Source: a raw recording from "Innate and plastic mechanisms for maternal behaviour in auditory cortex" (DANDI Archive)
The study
The authors image calcium in excitatory or inhibitory neurons of the auditory cortex of female mice during pure tones, pup distress calls and altered calls. They ask how much cortical sensitivity to these calls is innate, and how experience with pups and oxytocin shape it. Virgin females were co-housed with a mother and litter and tested for pup retrieval every 12 h.

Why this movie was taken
It is one of many recordings made at several co-housing stages, not chosen for what it shows. This virgin, a C57BL/6 mouse still classed as naive, was imaged in vivo 24 h before she first retrieved pups. Pitch-shifted versions of a pup call were played; the session name suggests call 71b shifted by 3, 6 and 9 semitones (our reading). Sound times are not stored. One grey panel: two-photon imaging of a calcium indicator (type not recorded) in excitatory neurons; a cell brightens as calcium rises with firing. The excerpt has 232 frames, about 0.26 s apart, 0 to 59.14 s on the clip's own clock, from raw frames 318-551 of 980. It is a 3-frame (0.8 s) running mean, lightly smoothed, with fixed contrast and no motion or bleaching correction. Brief events are blurred in time. Scale unknown; the picture may be rotated or mirrored.

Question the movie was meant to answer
Do excitatory neurons in this cortex change their calcium signal while pitch-shifted pup calls are played, and if so, which cells and when?

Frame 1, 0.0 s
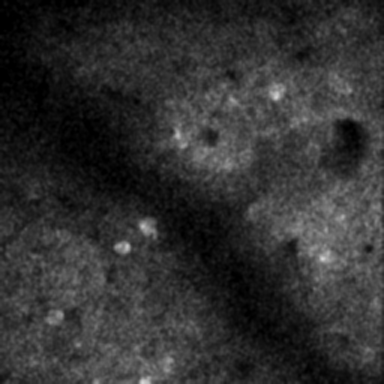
This is the auditory cortex of an awake or lightly restrained virgin mouse (her state is not given), where excitatory neurons, mostly pyramidal cells, receive sound-driven input from the thalamus and from one another. When such a cell fires, voltage-gated channels admit calcium, the indicator binds it, and the soma brightens quickly, then fades over roughly a second as calcium is pumped out and released from the indicator. Cortical firing is typically sparse, so most cells should be quiet at any moment. The experiment asks whether pitch-shifted pup calls drive these cells a day before this female first retrieves, and how far from the natural pitch a call can move and still do so.

At this moment most somata barely stand out from the neuropil, the mesh of labelled dendrites and axons that gives the diffuse glow, which fits low resting calcium. A handful of somata are brighter, including a neighbouring pair beside the broad dark band; they may be firing or may simply hold more indicator, and one frame cannot separate these. The band is probably the shadow of a surface vessel, which would hide activity beneath it, and the sharper dark holes are probably vessels crossing the plane, since blood carries no indicator.

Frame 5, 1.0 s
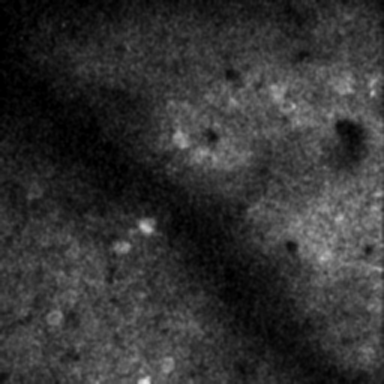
The neuropil and several neurons across the band from the pair probably take in calcium together. The diffuse glow there, from many labelled dendrites and axons, begins to rise after about 0.3–0.5 s. In step with it a ring-shaped soma emerges over about half a second beside a bright neuron that dims slightly, and thin processes light up near the field's edge. The ring is probably indicator-filled cytoplasm around a nucleus that excludes it.

The vessels keep their outlines within the noise and the quiet somata stay in place, so shared synaptic input followed by spiking explains this better than the brain moving in depth, although a very small shift cannot be excluded. Of the pair, the cell farther from the band dims while its neighbour stays bright, which fits calcium being cleared in one cell only. A call could supply such shared input, but so could spontaneous network activity, and one episode cannot tell them apart.

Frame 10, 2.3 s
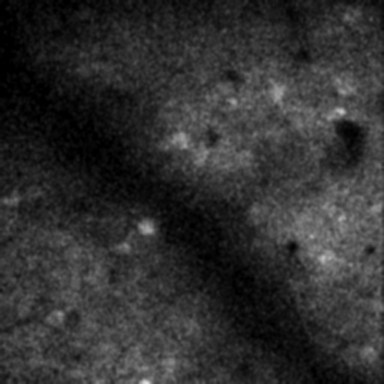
The shared calcium rise passes its peak and the cells clear it. The neuropil glow across the band peaks near 1.3 s and is close to its starting level by 2.3 s. The ring-shaped soma peaks near 1.5 s and falls with a time constant of somewhat under a second, as expected for an indicator reporting a short burst of spikes, and the thin processes fade with it.

A further neuron joins late: a cell hugging the large vessel appears around 1.3–1.5 s, peaks near 2.0 s and starts to dim by 2.3 s. Its smooth rise and fall fits a short burst that began after the others. The tissue slides slightly sideways from about 2 s, so part of its late change, and of the large vessel's altered profile, may be movement. The farther pair cell dims steadily to a faint outline and its neighbour only slightly, both following their own course rather than the shared rise.

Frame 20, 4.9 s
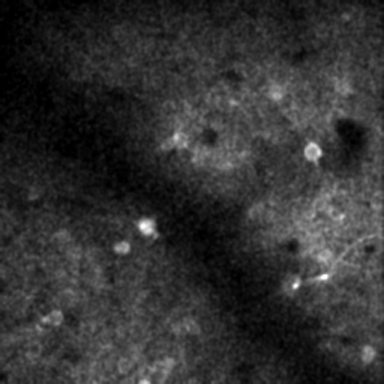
One neuron beside the large vessel now gives the best evidence so far of real firing. Its soma comes into view as a faint ring by about 3.1 s, probably through plane drift, and keeps much the same outline until 4.1 s. It then brightens sharply by 4.4 s and further by 4.9 s at nearly unchanged size. A cell already in focus that gains signal this way probably admitted calcium during a burst of spikes, although a short process appearing at its base means some depth shift remains possible.

A crescent-shaped cell farther from the vessel brightens at 3.6–4.1 s and fades by 4.9 s, which fits a shorter transient or a brief passage through the plane. A thin, branched neurite with two bright spots emerges from 4.4 s. It could be filling with calcium, but the small vessel beside it also blurs, so the plane may simply be cutting along it. Both somata of the pair also brighten late. Without sound times, none of this can be tied to calls.

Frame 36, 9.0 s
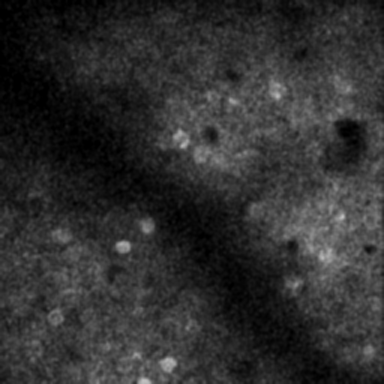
Separate groups of neurons probably fire in two brief episodes, and most of this interval is the calcium clearing afterwards. The cell beside the large vessel fades from 4.9 s to a faint ring by 6.9 s while keeping its outline, which strengthens the case that it had fired. The brighter cell of the pair dims over the same period.

By 6.9 s three sites brighten together: the other cell of the pair, a soma near the field's edge on the same side of the band, and, across the band, the neurite with the soma at its base. The nearby small vessels change little, so shared calcium entry is more likely than drift. The neurite also lights up in the same place for a second time, which weakens my earlier suggestion that the plane was simply cutting along it. It is gone by 7.7 s while the two somata fade more slowly, probably because thin processes clear calcium faster.

A call could have driven this synchrony, but so could spontaneous network activity.

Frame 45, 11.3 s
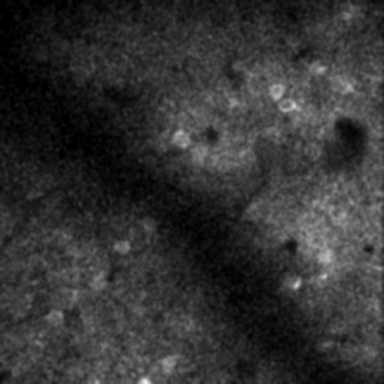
Calcium rises together across the tissue again, about 10 s after the first such rise. The neuropil begins to brighten near 10.5 s and is still climbing at 11.3 s, now on both sides of the band. The same ring-shaped soma reappears beside the neuron whose compact spot has opened into a ring, and a soma between it and the large vessel lights up too. The soma across the band that fired with its neurite at 6.9 s brightens again. The vessels do not change consistently, and a dark branch that stands out from the band is probably a small vessel seen against the brighter neuropil. Recurrence of the same cell with the same shape fits repeated shared drive better than the plane returning to one depth. A repeated call is an obvious candidate, though two episodes could also be chance.

Earlier, one neuron in the far corner beyond the large vessel probably fires alone, rising at 9.7 s and peaking near 10.2 s, while the pair and the soma near the field's edge on that side finish clearing their calcium.

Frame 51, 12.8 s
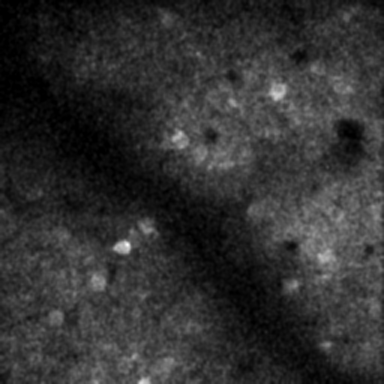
The shared rise peaks and clears, and two further groups of neurons fire as it ends. The neuropil peaks near 11.5 s and is back near its starting level by about 12.6 s. The ring-shaped soma falls to half by 12.5 s, shrinking to its brightest spot as it dims, which fits calcium clearance.

On the pair's side, a soma beside a small vessel brightens from 11.0–11.5 s, peaks near 11.8 s with fine processes around it, then dims. A small spot along the far margin of the band follows much the same course. These cells are probably driven by the same episode, with slightly later or longer firing.

As they dim, the farther pair cell brightens steeply from 12.3 to 12.8 s and its neighbour more modestly, while across the band the ring's former neighbour also brightens sharply. Three cells rising after the neuropil has fallen suggests separate shared input, perhaps local recurrent activity. Whether a call set off the whole sequence cannot be told.

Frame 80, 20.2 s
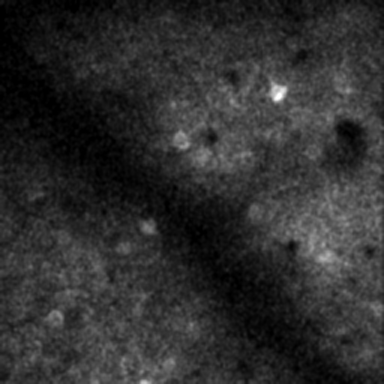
Three neurons first fire together, and then individual cells fire in turn. Both cells of the pair and the former neighbour of the ring across the band all peak at about 13.1–13.3 s, while the neuropil stays near its low level, so refocusing now looks less likely for the 12.8 s rise. All three then fade as calcium is cleared. The pair cell nearer the band next follows its own course: it is dim at 15.4 s, rises at 16.4 s, peaks near 17.5 s and is fading by 18.9 s, while its neighbour stays dim. A depth shift is unlikely to brighten only one of two adjacent cells.

The strongest event so far follows across the band, where the soma that had joined in at 13.3 s is faint at 17.7 s, saturates the display by 18.9 s and remains bright at 20.2 s. A short process, probably a proximal dendrite, stands out with it, which fits a strong spike burst with calcium in both compartments. Most other somata stay quiet, so activity is sparse between the shared rises.

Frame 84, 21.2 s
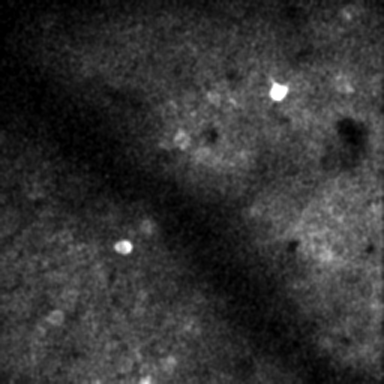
A third tissue-wide calcium rise starts, about 10 s after the second, and two strongly firing neurons overlap with it. The neuropil is at its lowest at 20.2–20.5 s and has made about half its climb by 21.2 s. The ring-shaped soma and the soma between it and the large vessel begin to rise from about 20.7–21.0 s. A third recurrence at nearly the same interval makes a repeated external trigger, such as a call, more likely than chance.

In the pair, the cell farther from the band is faint at 20.2–20.5 s, brightens by 20.7 s and climbs steeply to 21.2 s, while its neighbour dims slightly. Across the band, the soma already bright since 18.9 s gains signal again from 20.7 s, which suggests further spiking before the last load is cleared; saturation hides its peak. Both start as early as the neuropil or slightly before it, so they could share the trigger or merely coincide. The tissue also slides slightly sideways between 20.5 and 21.5 s, so small changes at vessel edges should not be read as biology.

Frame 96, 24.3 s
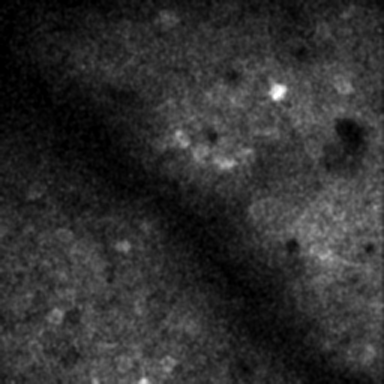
The tissue-wide rise reaches its peak and clears, and further neurons fire in its wake. The neuropil peaks near 22.0 s, about 11% above its level before the rise, the largest so far, and falls back over the next two seconds. The ring-shaped soma peaks at 22.0 s, the soma between it and the large vessel near 22.5 s, and on the pair's side the soma beside a small vessel near 22.3 s. These are the cells that rose at 11.5–12 s, so the same small group is probably recruited each time.

A tapered structure between a small vessel and the band lights up between 22.8 and 23.3 s, peaks near 23.6 s and fades by 24.3 s, perhaps a dendrite or a soma grazed by the plane. A thin neurite near the field's edge brightens at 22.8 s and is gone by 23.8 s. Both could follow from the same drive with a delay.

The strong soma dips near 22.0–22.3 s, regains signal by 22.8 s and then decays, which supports repeated bursts, while the farther pair cell is faint by 24.3 s.

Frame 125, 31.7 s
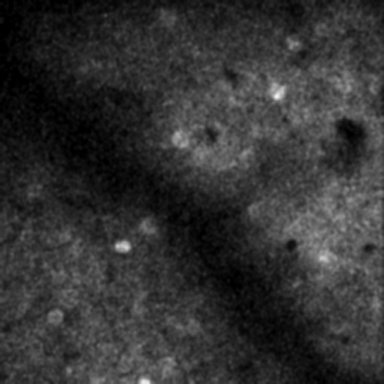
Neurons fire mostly in turn until a fourth shared calcium rise begins. A neuron in the far corner beyond the large vessel rises at 25.1–25.6 s and fades over the next few seconds. The farther pair cell then gives its largest rise so far: it is faint at 26.1 s and saturates the display by 26.9 s, while its neighbour stays dim, so a strong spike burst is much likelier than refocusing. It decays to 29.7 s and then rises again from 30.0 to 31.2 s, a second, smaller burst. The strong soma across the band, after clearing its earlier load, fires a brief burst at 27.4 s.

From about 30.7 s the strong soma rises again, the nearer pair cell brightens, and a soma beside a small vessel across the band appears. The neuropil climbs with them and is near its peak by 31.7 s, again about 10 s after the last rise. The tissue slides slightly sideways around 30.7 s, so small edge changes there are unreliable, but the interval now makes a repeated trigger the better explanation. The trigger is probably a call.

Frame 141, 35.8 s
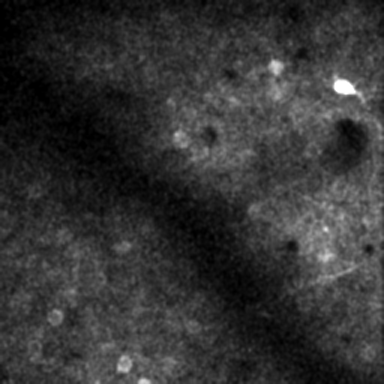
The neuron above the large vessel probably fires a very strong burst at the end of this interval, with several other cells. Its soma is at most a faint patch until 35.1 s and saturates the display by 35.8 s, and a process from it lights up and curves around the vessel. Calcium in both soma and neurite fits intense spiking. Over the same half second a soma emerges beside the strong one, a soma near the field's edge on the pair's side brightens, a thin neurite across the band lights up, and the neuropil rises. The timing is about 4 s after the last tissue-wide rise, and the ring-shaped soma of the recurring group barely responds. This is therefore probably a different ensemble, perhaps driven by spontaneous activity, movement or arousal. A small depth shift may contribute, because the fine texture of the tissue changes slightly.

Earlier, the shared rise peaks near 32.0 s and clears by about 34 s, with only a weak signal in the ring-shaped soma. The strong soma dips near 32.2 s, rebounds at 33.0 s and decays, consistent with another burst, while the pair cell fades.

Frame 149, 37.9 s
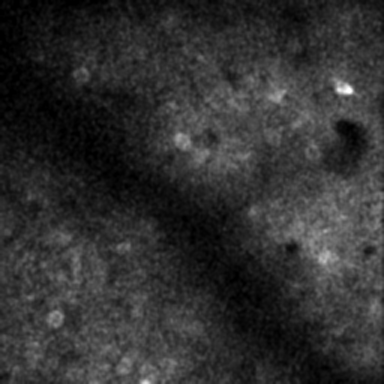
The neuron above the large vessel is probably clearing a heavy calcium load, while the ensemble that fired with it switches on and off. Its soma stays saturated to about 37.1 s and then dims patchily by 37.9 s; its process fades first, as expected where thin neurites clear calcium quickly.

A neuron near the field's edge on the pair's side peaks near 36.4 s with fine processes fanning out, then is faint by 37.6 s; calcium in soma and dendrites fits a burst. The soma beside the strong one peaks near 36.1 s and is gone within about a second. Two more somata near the band, one on each side, peak at 36.6–36.9 s. This staggered spread over about a second, with ordinary decay in each cell, fits co-active neurons better than refocusing. A faint ring beyond the band appears at 37.6–37.9 s, probably another cell taking in calcium. The tissue begins to slide sideways from about 37.4 s, so the last changes are less certain. The episode falls between the roughly 10 s rises, so spontaneous or movement-related activity may drive it.

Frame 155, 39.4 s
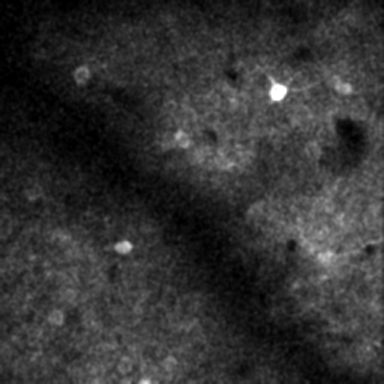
The farther pair cell and the strong soma across the band probably fire in sequence, the second far more strongly. The pair cell, now oval in outline but in the same place as before, is faint at 37.9 s and gains signal in steps through 39.4 s, which fits calcium building up over several spikes. The strong soma is a faint patch until 38.7–38.9 s, brightens slightly at 39.2 s and saturates the display by 39.4 s. Fine processes, probably dendrites or an axon, light up with it. Because the running mean dilutes a sudden rise, the underlying calcium jump was probably very steep, as in an intense burst.

The tissue slides sideways, is most displaced near 38.3 s and returns by about 39.2 s. This may explain why a ring-shaped soma beyond the band fades and returns, but it is too small to account for a soma going from faint to saturated. The neuron above the large vessel keeps dimming to about 38.7 s, then levels off with a slight rise at 39.4 s. The neuropil is rising too, without the ring-shaped soma of the recurring group.

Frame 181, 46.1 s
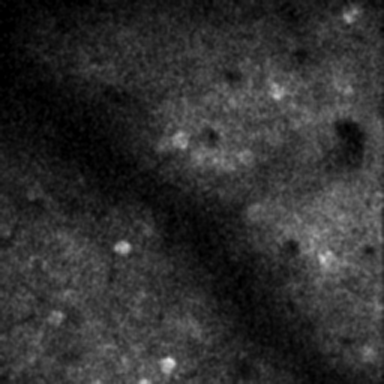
Neurons on both sides of the band burst together twice, with a fifth tissue-wide calcium rise between the two. At 40.2–41.0 s the farther pair cell, the soma near the field's edge on its side and a tapered structure near the band, probably the one active at 23.6 s, all peak and then fade. At about 44.5 s the same three rise again, the edge soma to saturation, and the nearer pair cell joins in. Repetition of one combination suggests shared input.

Between them the neuropil climbs from about 41.5 s, peaks near 42.5 s and clears by about 43.5 s, some 10 s after the fourth rise. The ring-shaped soma, the soma between it and the large vessel, and the soma beside a small vessel on the pair's side peak with it, as they did at 11.5 and 22 s. This regular return of the same cells supports a repeated trigger, probably a call.

The strong soma stays saturated to about 43.3 s, holds a plateau to 44.8 s and is a faint patch by 46.1 s, so it probably kept spiking while its fine processes faded early.

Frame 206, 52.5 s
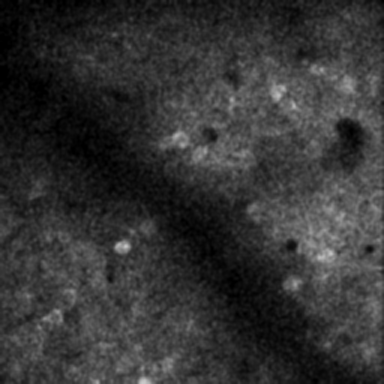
A neuron beside the band, opposite the pair, probably fires an intense burst and then clears its calcium over several seconds. Its soma, faint at 46.1 s, is very bright by 47.1 s together with a short process and a longer neurite that continues from it. These are the soma and neurite that lit up together at 4.9 and 6.9 s, so they probably belong to one cell; the tapered structure of 23.6 and 40.5 s is a different site nearer a small vessel. The processes largely fade by 49.2 s while the soma decays more slowly.

Another soma across the band also flashes at 47.1 s, as the farther pair cell gains signal. The pair cell dims by 49.2 s and recovers at 50.4–51.2 s, when its neighbour brightens modestly. The strong soma bursts at 51.2–51.7 s and the neuron beside the band regains some signal. These rises begin just before or with a sixth climb of the neuropil, which is near its peak by 52.5 s, again about 10 s after the last. The ring-shaped soma and its partner rise with it, so faint somata appearing now are probably active rather than refocused.

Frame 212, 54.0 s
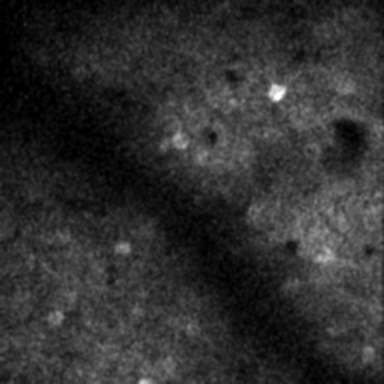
The sixth tissue-wide calcium rise peaks and clears, and then the strong soma across the band fires. The neuropil peaks near 52.7 s and is back near its starting level by about 54.0 s. The ring-shaped soma and the soma between it and the large vessel peak at 52.7 s and fade together by 53.5–54.0 s, as expected when a shared burst stops and calcium is cleared. The soma beside a small vessel on the pair's side shows a weaker peak at the same time.

The strong soma is dimming at 52.7–53.2 s, then climbs at each step from about 53.5 s and nearly saturates the display by 54.0 s, keeping its place. It rises while its neighbours fall, so it does not simply share their drive, and a gain in focus cannot explain it; calcium building up over successive spikes is likelier. The farther pair cell dims gradually over the same period. The recurring group and the strong soma thus behave as separate sets: one returns with the roughly 10 s rise, the other fires at its own times.

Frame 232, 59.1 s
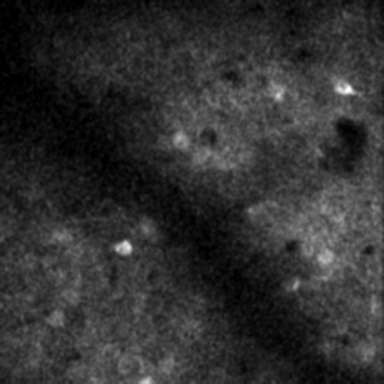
Neurons across the band and the pair burst in turn after the last shared rise. The strong soma saturates the display through 55.8 s with short processes visible, then fades in place to a faint soma by 58.4 s, as expected when spiking stops. The pair's two cells brighten together at 55.6–55.8 s, fade by 58.4 s and rise again at 59.1 s, the farther one more strongly, which suggests occasional common input.

The neuron above the large vessel is a faint patch until 57.3 s, then saturates by 58.4 s with a process. The soma beside the strong one brightens with it, as at 35.8–36.1 s, so these two probably share input. The tissue slides slightly sideways at about 58.6 s, so movement or arousal may accompany this pairing.

Over the excerpt, sparse neurons clearly change their calcium, and the neuropil rose with one small group of cells about every 10 s. That rhythm is probably the response to playback, but without stored sound times the individual strong bursts, which mostly fall outside it, cannot be assigned to a call.

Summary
Two kinds of activity run through this minute of auditory cortex. The first is regular. About every 10.2 s the neuropil brightens by 4–11%, peaking at 1.3, 11.5, 22.0, 32.0, 42.5 and 52.7 s. Each rise lasts about two seconds, appears across the band every time and reaches the pair's side clearly in four of six. A small group of cells rises with it: a ring-shaped soma beside the strong soma and another between that soma and the large vessel join all six times, the ring-shaped one only weakly at 32.0 s. A soma beside a small vessel on the pair's side and a spot along the band's far margin join in four. They decay within about a second, as calcium transients do.

The second is irregular. The farther pair cell bursts at 6.9, 13.1, 21.5, 27.1, 41.0 and 44.5 s, the strong soma across the band at 19, 22.8, 39.7 and 55.6 s among others, and the neuron above the large vessel at 35.8 and 58.4 s. A soma beside the band fires with its neurite at 4.9–6.9 and 47.1 s. Several cells join in episodes at 35.8–36.9, 40.5 and 44.5 s.

The tissue slides slightly sideways at times, notably near 2.6, 20.6, 30.7, 38.3 and 58.6 s. Vessel outlines do not follow the 10 s rhythm, so cells that come and go with it are probably firing rather than refocusing.

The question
Probably yes. The 10.2 s rhythm is what trials of fixed length would produce: it matches 40 raw frames, and the lengths of this and the other listed recordings all equal 20 frames plus whole cycles of 40. In two other mice, one hearing pitch-shifted calls and one hearing other pup calls, the neuropil rises at the same phase of that cycle; three further recordings show no significant lock. So the responsive elements here are probably the neuropil and the small recurring group, about one second into each cycle. The strongest bursts are not locked to it and look mostly spontaneous.

This remains an inference, because sound times are not stored. Slow vascular rhythms near 0.1 Hz exist (in human cortex, PMC6099526), but they would not readily explain brief transients in particular cells or the shared phase. Sound can also act through small body movements, as shown in visual cortex (PMC9905016). Which pitch was played in each cycle is unknown, so pitch preference cannot be judged. Smoothing blurs onsets and saturation hides peaks.

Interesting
1. The recurring cells join in differing strength and number from one rise to the next. They could be following the pitch shift, or varying from trial to trial, since in auditory cortex repeats of one sound recruit differing ensembles (PMC12685297). Confidence in the variation is high, in its cause low. Test: sort motion-corrected trials by pitch using the stimulus log.

2. The most vigorous neurons seem to ignore the 10 s rhythm, while modest responders follow it. Strong ongoing firing and call sensitivity may belong to different cells before retrieval begins. I am fairly confident of the separation in this minute, less that it generalises. Test: compare locking and burst size per cell over all trials, and again after she retrieves.

3. The neuron above the large vessel and a soma beside the strong one fire together at both 35.8 and 58.4 s, off the rhythm. They may share input tied to movement or arousal, since the tissue shifts within a few seconds of the first event and during the second. Confidence is low, with two events. Test: record pupil and body movement with a calcium-insensitive label.

